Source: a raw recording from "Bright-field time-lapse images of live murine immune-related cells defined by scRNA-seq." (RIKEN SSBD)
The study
The depositors filmed single live mouse cells in bright field, then isolated each with an automated cell picker and profiled it by single-cell RNA sequencing, which gave its type. One set covers three cell lines (T cell, leukemia, hematopoietic progenitor); the other covers primary peripheral blood mononuclear cells (CD4+ T, CD8+ T and B cells).

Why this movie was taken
It is one of many recordings in a collection pairing label-free movies with sequencing-defined cell types, and was not chosen for any event. It shows one primary blood B cell. No treatment, stimulus or control is recorded; medium, temperature and substrate are unknown. Imaging was transmitted light on a Nikon Ti2-E, 20x objective, one focal plane. Grey level is optical contrast and depends on focus; there is no reporter. There are 30 frames, 1 min apart, 0 to 29 min, in a single panel 32 x 32 µm. Frames were enlarged 4x to 400 x 400 pixels (0.08 µm per pixel shown, 0.32 µm originally), with fixed contrast and no averaging. The crop appears re-centred on the cell in each frame (inferred), so travel cannot be read and surrounding objects may shift. Any other cell is of unknown type.

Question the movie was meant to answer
What do the outline, size and internal bright-field texture of this B cell look like over 29 min, and do they change?

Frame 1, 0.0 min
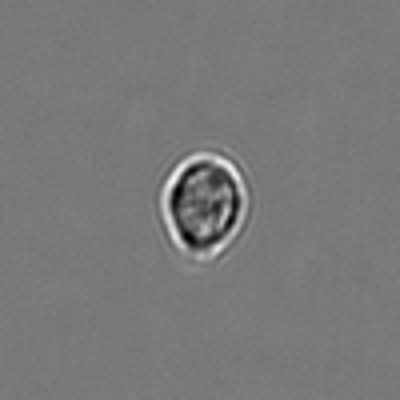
This primary mouse blood B cell is intact and compact, with the build of a small resting lymphocyte. Its body measures roughly 5.5 by 7 µm inside the bright diffraction rim, and no neighbour touches it. In circulating B cells generally, a nucleus packed with condensed chromatin fills most of the volume, leaving a thin shell of cytoplasm with a few mitochondria. Beneath the membrane, an actomyosin cortex holds the cell rounded. When it slackens or contracts locally, the cell can bulge, extend a protrusion or polarise into a front and a trailing uropod, often within minutes.

The cell is not quite round now: it is egg-shaped, narrowing to a blunt pole where the rim is weaker and slightly drawn out. That could be mild cortical polarity, a small protrusion or simply a tilted cell, and one frame cannot decide. The mottled interior probably combines clumped chromatin with overlying organelles, but without a label neither can be assigned. The sharp, continuous edge elsewhere, with no blebs or swelling, gives no sign of death.

With no stimulus recorded, the movie probes baseline behaviour: whether the cortex holds this shape and the contents stay put over 29 min. Because the crop probably follows the cell, migration cannot be judged.

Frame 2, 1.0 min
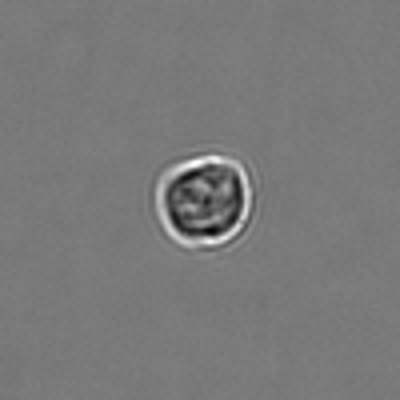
The B cell has rounded up within a minute, so the egg shape was not a fixed form. The body, about 5.5 by 7 µm before, is now roughly 6 µm across both ways, and the drawn-out pole with its weak rim is gone, leaving a continuous edge. The projected area is about the same, which fits a cell redistributing its contents at constant volume rather than swelling or shrinking. Cortical actomyosin probably pulled the blunt pole in while the sides relaxed outward.

Rotation in the plane alone cannot explain the lost elongation, but tumbling to a different viewing angle could explain part of it. One flank is now flattened and meets its neighbour at a blunt corner, which favours some real deformation of a soft cortex. The mottled interior has also rearranged; nuclear rotation, organelle movement, whole-cell tumbling or a focus shift could each do this. The cell shows no blebs or loss of edge integrity.

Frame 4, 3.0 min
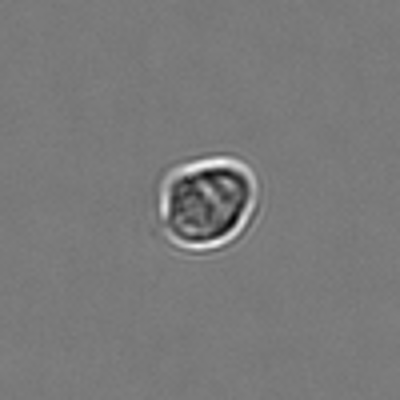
The B cell holds its rounded form for only about a minute before deforming again. It is still nearly circular at 2 min, but by 3 min it is lopsided, roughly 7 µm long and nearer 6 µm across, with one full, rounded end and two flattened flanks. Projected area changes little, so the cell is again reshaping without obvious swelling or shrinkage. Elongation, rounding and renewed elongation within 3 min suggest a soft cortex whose actomyosin tension fluctuates from place to place, though tumbling of an asymmetric cell would give a similar sequence.

The bright rim is now interrupted at one small spot on the flank away from the full end, with a faint dark trace just outside. The cell may have a fine protrusion or membrane fold there, or merely a locally tilted edge; the body beneath stays sharply bounded, so this is not evidence of rupture. The interior pattern has changed at every minute, too fast to track any single organelle or chromatin clump. Stable front–rear polarity is not yet shown.

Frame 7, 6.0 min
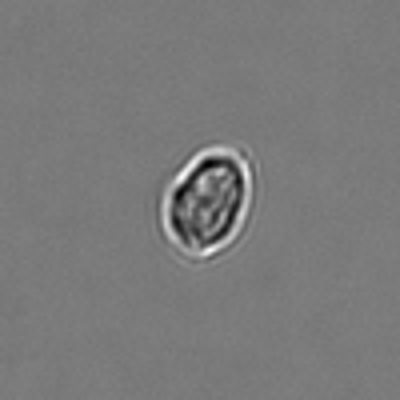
The B cell's cortex gives way locally, recovers, and then the whole cell lengthens. At 4 min the weak spot noted earlier has widened into a low, blunt lobe about 1-2 µm across with a faint outer boundary. This favours a protrusion or membrane fold over mere edge tilt. By 5 min the distinct lobe is gone and only a softer edge remains, so it was probably drawn back or flattened into the body, though it may have turned out of view.

Most of the elongation comes between 5 and 6 min, when the body reaches roughly 7.5 by 5 µm, its narrowest so far. Projected area falls little if at all, so shape changed more than size. Actomyosin probably squeezes the flanks while the poles yield; tumbling could add to this, but the angular flank suggests real deformation. A pale break in the dark inner edge marks one pole and a tiny dark spot lies just outside the other, so neither is clearly a front or uropod.

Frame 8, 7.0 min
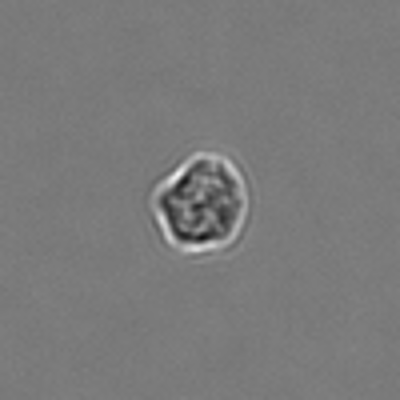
The B cell loses its elongated form within a minute and becomes angular, so the 6 min stretch was another transient shape rather than the start of stable polarity. Its body shortens to about 7 µm and widens to roughly 6 µm. Projected area falls slightly, by something like 5–10%, which fits a body gathering up a little and gives no clear sign of a volume change.

One flank now pushes out as a blunt corner with a weaker rim, between straight to slightly hollowed sides. Turning a smooth egg shape would not produce that outline, which strengthens the case for real deformation, although tumbling may still contribute. Probably the cortex is taut along the flat sides and yields at the corner, where cytoplasm or a small protrusion fills in.

The dark inner edge has faded around much of the cell and the mottling is spread more evenly. Spreading flatter should have enlarged the outline, so a turned cell or a focus shift is the likelier reason. The outer boundary remains closed, without blebs.

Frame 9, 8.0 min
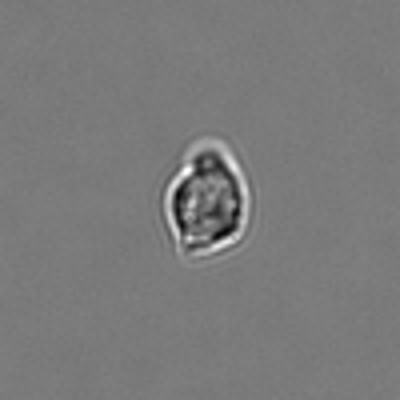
The B cell pushes out a distinct lobe at one end within a minute and becomes pear-shaped, its most polarised form so far. The 7 min corner is gone and that flank is now smoothly curved. The body has narrowed to about 5 µm and lengthened to nearly 8 µm. Projected area rises slightly, by about 5%, as expected if the lobe adds outline while the body is squeezed; there is no clear swelling.

The lobe is about 2 µm across, with a broad, weak rim and a sharp shoulder on one side where it joins the body. This is hard to get by tumbling alone and strengthens the case for active deformation. Probably cortical contraction squeezes the body and cytoplasm flows into a yielding pole, while the bulkier nucleus stays behind. A pressure-driven bleb or an actin-driven pseudopod would look alike here; blebs in other cells inflate in tens of seconds (PMC9337749), so frames a minute apart miss the growth that would separate them. The small pale spot inside the lobe could be an organelle or vesicle.

The opposite end tapers to a faint-edged corner, perhaps a trailing tip or second protrusion. Whether this is a front and rear depends on the lobe persisting.

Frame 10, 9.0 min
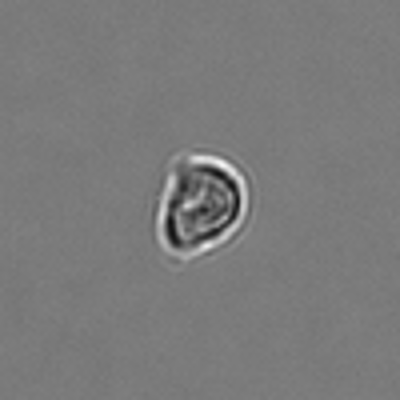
The B cell takes back its lobe within a minute, so the 8 min pear shape was not the start of a lasting front and rear. The body shortens from about 8 to 7 µm and widens to nearly 6 µm, becoming D-shaped, with one full, curved flank and one nearly straight flank. The cortex has probably re-tensed around the lobe and pushed its cytoplasm back into the body. That fits either a retracting bleb or a collapsing pseudopod, and tumbling may have hidden part of it.

A narrow gap in the rim, with a faint outline beyond it, remains at the corner near the former lobe. It may be a remnant of the lobe or a new weak spot. The opposite corner has become rounder and more closed.

The dark inner edge is thicker and smoother, and curved bands replace the mottling. The cell may have thickened as it shortened, but a focus shift would also produce such bands, so they cannot be read as organelles. Projected area is similar or slightly smaller, and the cell shows no sign of rupture.

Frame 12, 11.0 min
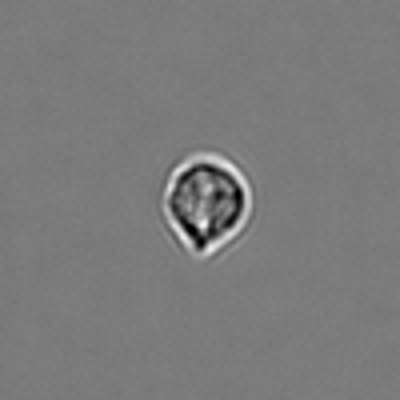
The B cell finishes rounding up, then draws one pole into a point, passing from D-shape to teardrop in two minutes. At 10 min the straight flank has filled out and the gap at the former lobe's corner is no longer evident, leaving a compact oval about 5.5 by 6.5 µm. By 11 min the body is about 6 by 7 µm, with straight sides meeting at a narrow tip opposite a full, rounded end.

This tip differs from the 8 min lobe: a bleb inflated by pressure usually has a round cap, whereas a tapered cone fits a small adhesion pulling on the cell or cortical contraction gathering one pole. A uropod could look similar, but migration is unreadable. The weak rim near this pole at 10 min may mark where it began, although tumbling could have brought another side into view.

A pale spot lies near the blunt end at 10 min and by the tip at 11 min, but cannot be followed as one organelle. The cell remains intact.

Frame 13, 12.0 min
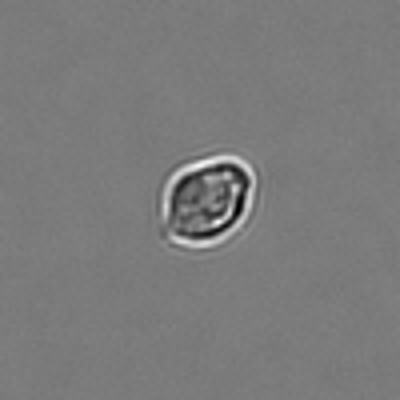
The B cell loses its pointed tip within a minute and stretches into an oblique oval, so the 11 min teardrop was as brief as the earlier lobe. The body goes from about 6 by 7 µm to roughly 5.5 by 7.5 µm at similar projected area, again reshaping without evident swelling. Because the tip did not last, a stable uropod or firm adhesion is less likely; the cortex probably relaxed there or the contact let go, though the tip may also have turned out of view.

One flank is slightly hollowed beside a full, rounded end, which suggests local cortical squeezing pushing cytoplasm toward that end. At the opposite pole the rim is interrupted, with a faint dark spot just outside, as at 3 min; a fine protrusion or membrane fold is plausible there. A pale curved band now follows the convex flank. It could be cytoplasm between nucleus and membrane, but focus can produce such bands.

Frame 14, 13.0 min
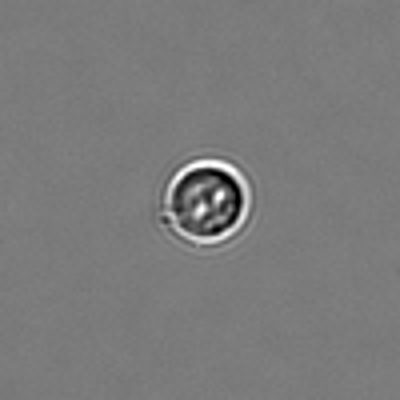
The B cell takes on its most nearly circular outline so far, going in one minute from an oblique oval of about 5.5 by 7.5 µm to a disc about 5.5 µm across. Projected area falls by perhaps 10–20%, while the rim and dark inner edge become stronger and more even. Two explanations fit. A flattened cell drawing up into a thicker sphere would do this without losing volume, probably as cortical tension becomes more uniform or a contact with the substrate lets go. Equally, an unchanged oval turned to stand on end would show a disc of this size, because the disc is as wide as the oval's short side.

The dark spot outside the pole persists and is now a distinct nub under 1 µm wide, seated in a notch in the rim. It may be a small protrusion, a retraction remnant or an attached particle. If it is the same spot, its staying at the edge argues against the end-on view, which would carry that pole inward, but nothing else marks the cell's orientation. Two bright central patches replace the curved band; a rounder or upright cell focuses light, so they need not be organelles.

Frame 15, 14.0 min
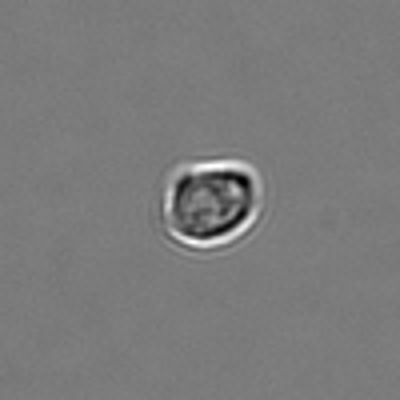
The B cell gives up its near-circular form within a minute: whatever evened out its outline at 13 min did not last. The disc about 5.5 µm across has become an angular, D-like body about 6.8 by 5.7 µm, with one flank straight to slightly hollowed and the opposite flank still curved. Projected area recovers all that was lost a minute earlier and the rim becomes weaker and uneven. A gain that large and that quickly reversed fits a rounded cell settling flatter again, or an upright cell tipping back on its side, better than swelling.

If the disc was a sphere, turning it could not create corners, so real deformation is likely; if it was an oval seen end-on, the straight flank still has to be new, since the 12 min oval was not D-shaped. Probably the cortex is taut along the straight flank and the ends, where the rim is broad and faint, bulge a little.

The nub is no longer distinct, though the rim stays weak near its former site. The cell may have drawn it in, or an attached particle may have detached or moved out of focus. The two bright central patches have also gone, supporting the view that they were largely optical effects.

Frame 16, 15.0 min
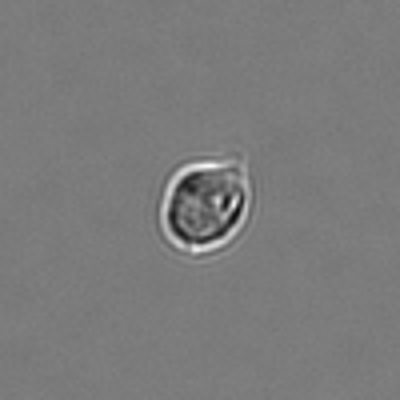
The B cell draws itself into a teardrop for the second time, with a pointed tip where one end of the straight flank already had a broad, faint rim at 14 min. That corner may have been a thin edge already being drawn out, while tension rounded up the rest. The body measures a little under 6 µm across and nearly 8 µm to the tip, at similar or slightly smaller projected area, so it is again reshaping without swelling.

The tip lacks the dark inner edge and its outline trails off faintly, as expected if the cell is thin there. Its pointed end would fit a small adhesion, a membrane fold or a pseudopod more easily than a round-capped bleb, though a thin cap could be too faint to see. The 11 min tip lasted under a minute, so this is not yet a uropod.

A dark spot between two bright patches now stands out near the flank beside the tip. It could be a vesicle, an organelle or a surface fold; focus could also sharpen it. A small notch marks the rim at the opposite pole, but the cell looks intact.

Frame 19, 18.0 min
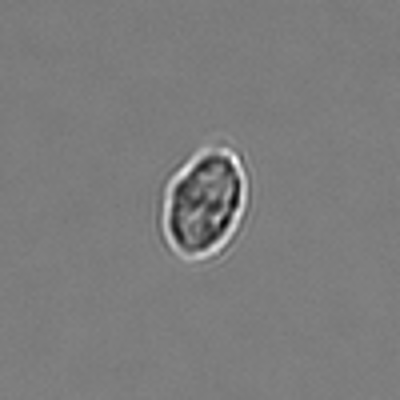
The B cell keeps one end active for three minutes, its steadiest axis so far. The 15 min tip grows into a broad, thin protrusion, is withdrawn within a minute, and the cell then squeezes itself long on nearly the same axis. At 16 min the extension is about 2.5 µm long and 2 µm wide, with a faint rounded outline and no visible mottling, so it is probably thin cytoplasm that excludes the nucleus. Its rounded cap admits a bleb as well as a thin actin-driven sheet.

By 17 min the body is compact, about 5 by 6.5 µm, with a stronger rim, as if cortical tension had gathered it into a thicker form. Only a bright spot marks the protrusion's approximate site, and the opposite pole, pale at 16 min, is now pointed.

At 18 min the point has blunted and the body reaches roughly 8 by 5 µm, with one slightly hollowed flank, probably from lateral contraction. A faint arc beyond the former protrusion's pole may be renewed extension. From 15 to 18 min the long axis stays within about 30° and within about 10° after 16 min, and the tip, the protrusion, the bright spot and the arc all lie at the same end. That looks like a short-lived front, but with no mark of orientation and no travel to read, lasting polarity remains unproven.

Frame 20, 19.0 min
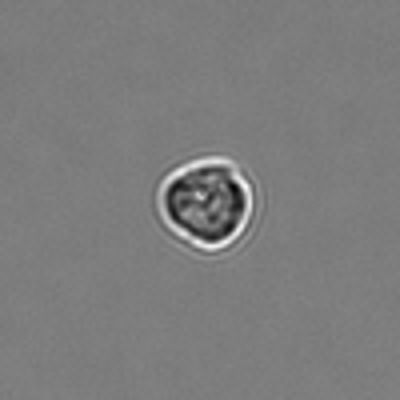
The B cell pulls back from its 18 min stretch within a minute and gathers into a rounded triangle, so lateral squeezing again failed to set up a lasting axis. The body shortens from about 8 to 6 µm and widens from 5 to about 6 µm. Projected area is similar or slightly smaller, and the dark inner edge is thicker along much of the outline, which fits a cell drawing up thicker rather than losing volume, though focus could contribute. Tumbling might shorten the oval, but the nearly straight flanks between blunt corners suggest uneven cortical tension.

The rim now steps inward at a small notch, close to where the bright spot sat at 18 min, near the former protrusion's pole. The cortex may be folded or pinched there, perhaps as excess membrane from the withdrawn extension buckles. The faint arc beyond that pole is gone, so the renewed extension I suggested did not develop. The interior is rearranged again, with no feature traceable, and the edge remains closed.

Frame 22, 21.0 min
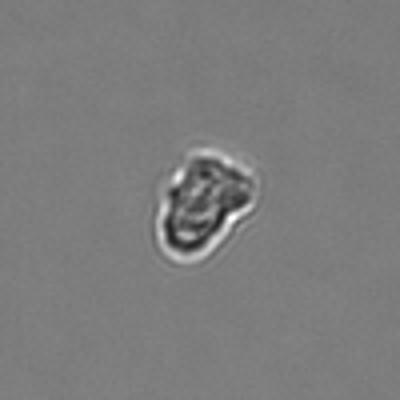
The B cell rounds up once more, then breaks symmetry within a minute into its most irregular shape so far. At 20 min it is nearly circular, about 6 µm across, with the notch reduced to a fine seam; the fold I suggested had probably smoothed out as tension evened.

By 21 min the body is roughly 7.5 µm long, with a smooth, firmly edged end about 4.5 µm wide and a broader, angular end that bulges about 2 µm to one side. Indentations on both flanks separate the two ends. Tumbling a smooth rounded cell would not create these concavities, so this is strong evidence for real deformation. Probably the cortex contracts around the flanks and cytoplasm pushes into the broad end, where the rim is weakest; blebbing or actin-driven protrusion could both contribute. The mottled lobe may contain organelles as well as cytosol.

Projected area rises by about 15–20%, one of the largest steps so far. A cell spreading flatter as it deforms would do this at constant volume; a single plane cannot exclude a brief volume change. Whether these ends become a lasting front and rear remains open.

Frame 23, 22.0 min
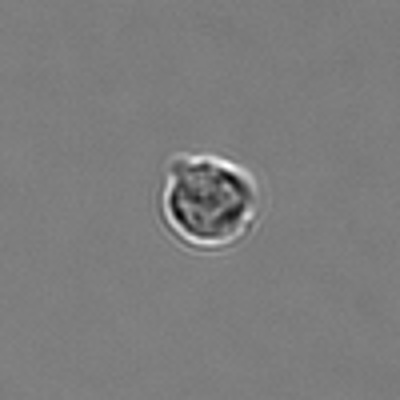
The B cell takes back its side bulge and rounds up within a minute, so the two-ended form at 21 min was not a lasting front and rear. The body shortens from about 7.5 to just over 6 µm and becomes nearly circular as both flank indentations fill out. Probably the local squeezing relaxed and a more even cortical tension returned cytoplasm from the bulge to the body. Projected area falls by about 12–14%, back to its 20 min value. A cell that flattened and then gathered up again explains that reversal more simply than volume gained and lost within two minutes.

The rounding is incomplete: a nub about 1 µm wide sits in a rim gap with a faint cap, and a bright spot beside a dark notch marks the opposite flank. Both lie near the former indentations, so they may be leftover folds, although rotation makes that match uncertain. The capped nub could equally be a small bleb or protrusion in progress. It resembles the 13 min nub, which also accompanied a rounder outline; this recurrence makes a chance attached particle less likely then.

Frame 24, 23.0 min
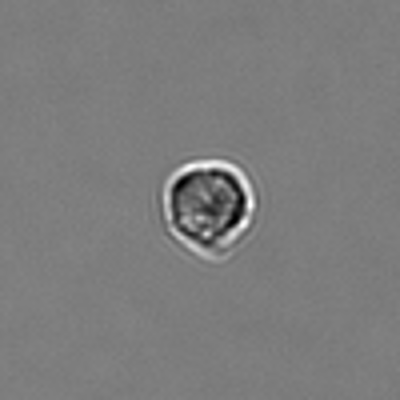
The B cell smooths out the 22 min nub and starts yielding at another site, so the nub did not grow into a lasting protrusion. The rim is now closed where the nub sat, and the body is slightly more compact, about 6 µm across, with a thicker dark inner edge. A cell drawing up thicker under more even cortical tension would look like this, although focus may contribute.

The rounding is again incomplete: two nearly straight flanks now meet at a blunt corner, almost opposite the former nub, extending the cell to about 7 µm. The rim there is weak, and one side ends inside the other with a narrow grey space between. A thin lip of cytoplasm or a membrane fold would fit, perhaps a small bleb or pseudopod beginning. It could also be the nub turned to a new position, since nothing marks the cell's orientation. The bright spot just inside the corner may be a vesicle or an optical effect of the fold.

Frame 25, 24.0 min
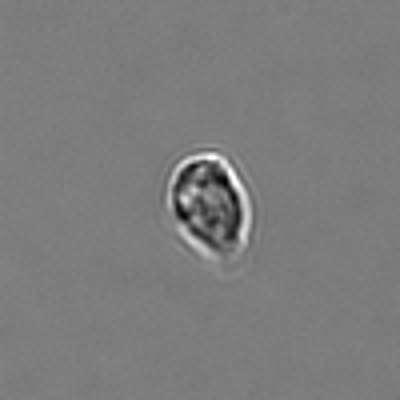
The B cell lengthens and pushes a faint, round-capped protrusion out of the weak corner seen at 23 min. This supports the earlier reading of a thin lip starting there: the corner was probably the beginning of this extension. The body narrows from about 6 to 5 µm and stretches to roughly 7.5 µm at similar projected area. The protrusion adds about 1.5 µm beyond the narrow end.

Probably the cortex tightens along the flanks, now straighter and converging on that end, and drives cytoplasm through the narrow pole. The extension is nearly textureless with only a pale outline, so it is likely thin and free of the nucleus, like the one at 16 min; a bleb or a thin actin-driven sheet would both fit.

The bright spot inside the corner is gone and bright patches now lie beside the opposite, blunt end, but they cannot be matched. The 16 min protrusion lasted under a minute, so this one does not yet establish a front.

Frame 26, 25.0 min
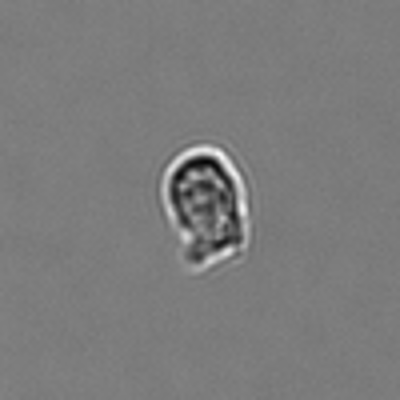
The B cell keeps the same end extended but rebuilds it within a minute, replacing the thin, round-capped protrusion with a broad, thicker end. The body lengthens from just under 8 to about 8.5 µm and stays just over 5 µm wide. Projected area rises by about 15%, as large an outline as any so far; filling the thin extension and spreading flatter would both enlarge it without swelling. The former narrow pole now ends in a straight, oblique, firmly edged face about 4 µm across, with a corner jutting sideways.

Mottling reaches into this end, so cytoplasm, perhaps with organelles, has probably filled it while the thin extension was withdrawn or absorbed; only a faint outline remains near its site. A straight face between corners fits cortex under tension, or membrane held by small contacts. The jutting corner has a weak rim, beside a bright spot and slight flank notch, so cortex may be folding there or a new bulge forming.

The blunt end stays smooth, with a more even dark inner edge. The cell has kept this long axis since 24 min, within about 10°, but the axis of 15 to 18 min held longer and was still lost, so one interval does not establish a front and rear.

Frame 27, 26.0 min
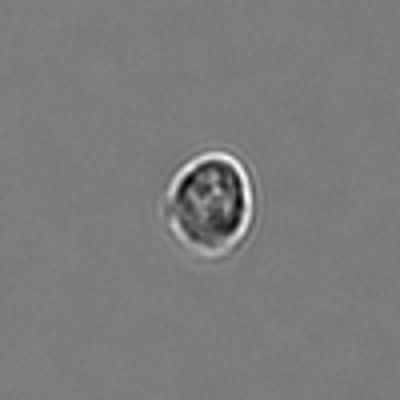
The B cell draws its broad, angular end back into the body within a minute, so the axis kept from 24 to 25 min did not become a stable front and rear. The body shortens from about 8 to 7 µm at a width near 5.5 µm, and a smooth oval replaces the straight face and jutting corner. Projected area falls somewhat, which fits a cell gathering into a thicker form as cortical tension evens out, rather than clear volume loss. Tumbling could shorten the outline too.

The rounding is incomplete. One flank has a rim gap about 1 µm wide, capped by a faint outline, on the same side as the former corner. It could be a remnant of that corner or a new small bleb or protrusion. Similar nubs accompanied rounding at 13 and 22 min, so leftover or buckled membrane is plausible, though unproven. One pole remains bluntly pointed, with a weaker rim and little dark inner edge, possibly another thin or yielding stretch. The interior is rearranged again, and the cell shows no sign of rupture.

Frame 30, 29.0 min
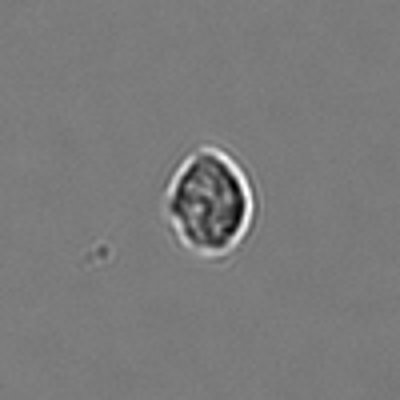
The B cell is still remodelling its cortex as the movie ends. By 27 min the flank with the rim gap has filled out into a broad, mottled lobe beneath a distinct indentation. Tumbling a smooth oval would not create that concavity, so local contraction probably pushed cytoplasm there. By 28 min the indentation has smoothed out, but the rim is faint at one corner of the narrower end. By 29 min that end is closed and rounded, the opposite pole is drawn into a blunt point, and a notch marks one flank, perhaps a fold.

The body ends near 7 by 5.5 µm, the size it had at the start. Over 29 min this cell repeatedly changed outline and apparent texture without sustained swelling, rupture or a lasting front and rear. A small particle about 6 µm away is new at 29 min. It has no visible link to the cell, and fainter specks also passed through the field at 16 and 17 min, so it is more likely drifting debris than a shed fragment.

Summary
This primary blood B cell behaves as a small, soft body whose shape probably follows uneven tension in its actomyosin cortex. Where the cortex tightens, flanks flatten or hollow; where it yields, cytoplasm pushes out; when tension evens, the cell rounds up. It began egg-shaped, about 5.5 by 7 µm (0 min), and rounded within a minute. It then alternated between elongation (6, 12, 18 min), lobes or thin protrusions (4, 8, 16, 24 min), pointed teardrops (11, 15 min) and near-round forms (13, 19, 22 min). The most irregular form, with both flanks indented, came at 21 min. Most shapes lasted a minute or less. One end stayed active on nearly one axis from 15 to 18 min, and another axis held from 24 to 25 min; both were lost. The cell ended as a blunt-pointed oval of about 7 by 5.5 µm (29 min), with no rupture and no lasting front or rear. Tumbling probably contributed, and an end-on view could explain the 13 min disc, but concavities and new corners show real deformation. Cortical mechanics are inferred, since nothing was labelled.

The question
The movie answers this partly. Outline is answered clearly: it changed almost every minute, from egg (0 min) to pear (8 min), near-disc (13 min), angular D (14 min), two-ended form (21 min), nubbed disc (22 min) and blunt-pointed oval (29 min). Size is partly answered: the body stayed about 5–8.5 µm across. Projected area dipped by 10–20% at 13 min and rose by about 15% at 21 and 25 min, each time reversing within a minute, with no sustained trend. One focal plane cannot give volume. Texture is answered only as appearance: from one minute to the next the mottling was barely more alike than chance, and turning it in the plane did not restore the match, so tumbling, deformation, focus or organelle movement must contribute. This restlessness is not typical of the B cells filmed here: two others stayed nearly round (length-to-width about 1.05–1.1 on average, against 1.24 here), and a third was mostly round once it was in the clear. It therefore cannot be called B-cell-specific.

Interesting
1. A weak or interrupted rim marks thin or freshly extended edge, and does not forecast the next deformation. A few cases suggested forecasting (14–15, 23–24 min), but across the movie the weakest site moved inward more often than outward in the next minute. Confidence is moderate, because orientation is unmarked and rotation would blur the test. Imaging F-actin and membrane together every few seconds would separate blebs, which inflate in tens of seconds in other cells (PMC9337749), from actin-driven protrusions; myosin II inhibition would test contractility.

2. The cell deformed repeatedly without keeping an axis for more than about three minutes, whereas a blood CD8+ T cell filmed in the same way kept a knob-like rear and a thin front throughout. The B cell may be unpolarised for lack of a cue or adhesion, or handling may have stirred it; leukaemic B cells adopt an amoeboid shape early in culture, distinct from the elongated motility that chemokine induces (PMC3995717). I am fairly sure of the instability, unsure of its cause. Adding CXCL13 and ICAM-1, which naive B cells meet in follicles (PMC9627044), varying temperature and tracking uncropped positions would test this.

3. Small nubs or rim gaps accompanied rounder outlines (13, 22, 26 min), perhaps excess membrane buckling as the surface shrinks. Confidence is low: another B cell in the set put out small protrusions while its body stayed round, so rounding may not be needed, and new blebs would look similar. Fast three-dimensional membrane imaging could measure surface area and volume and show whether nubs form as the cell rounds.

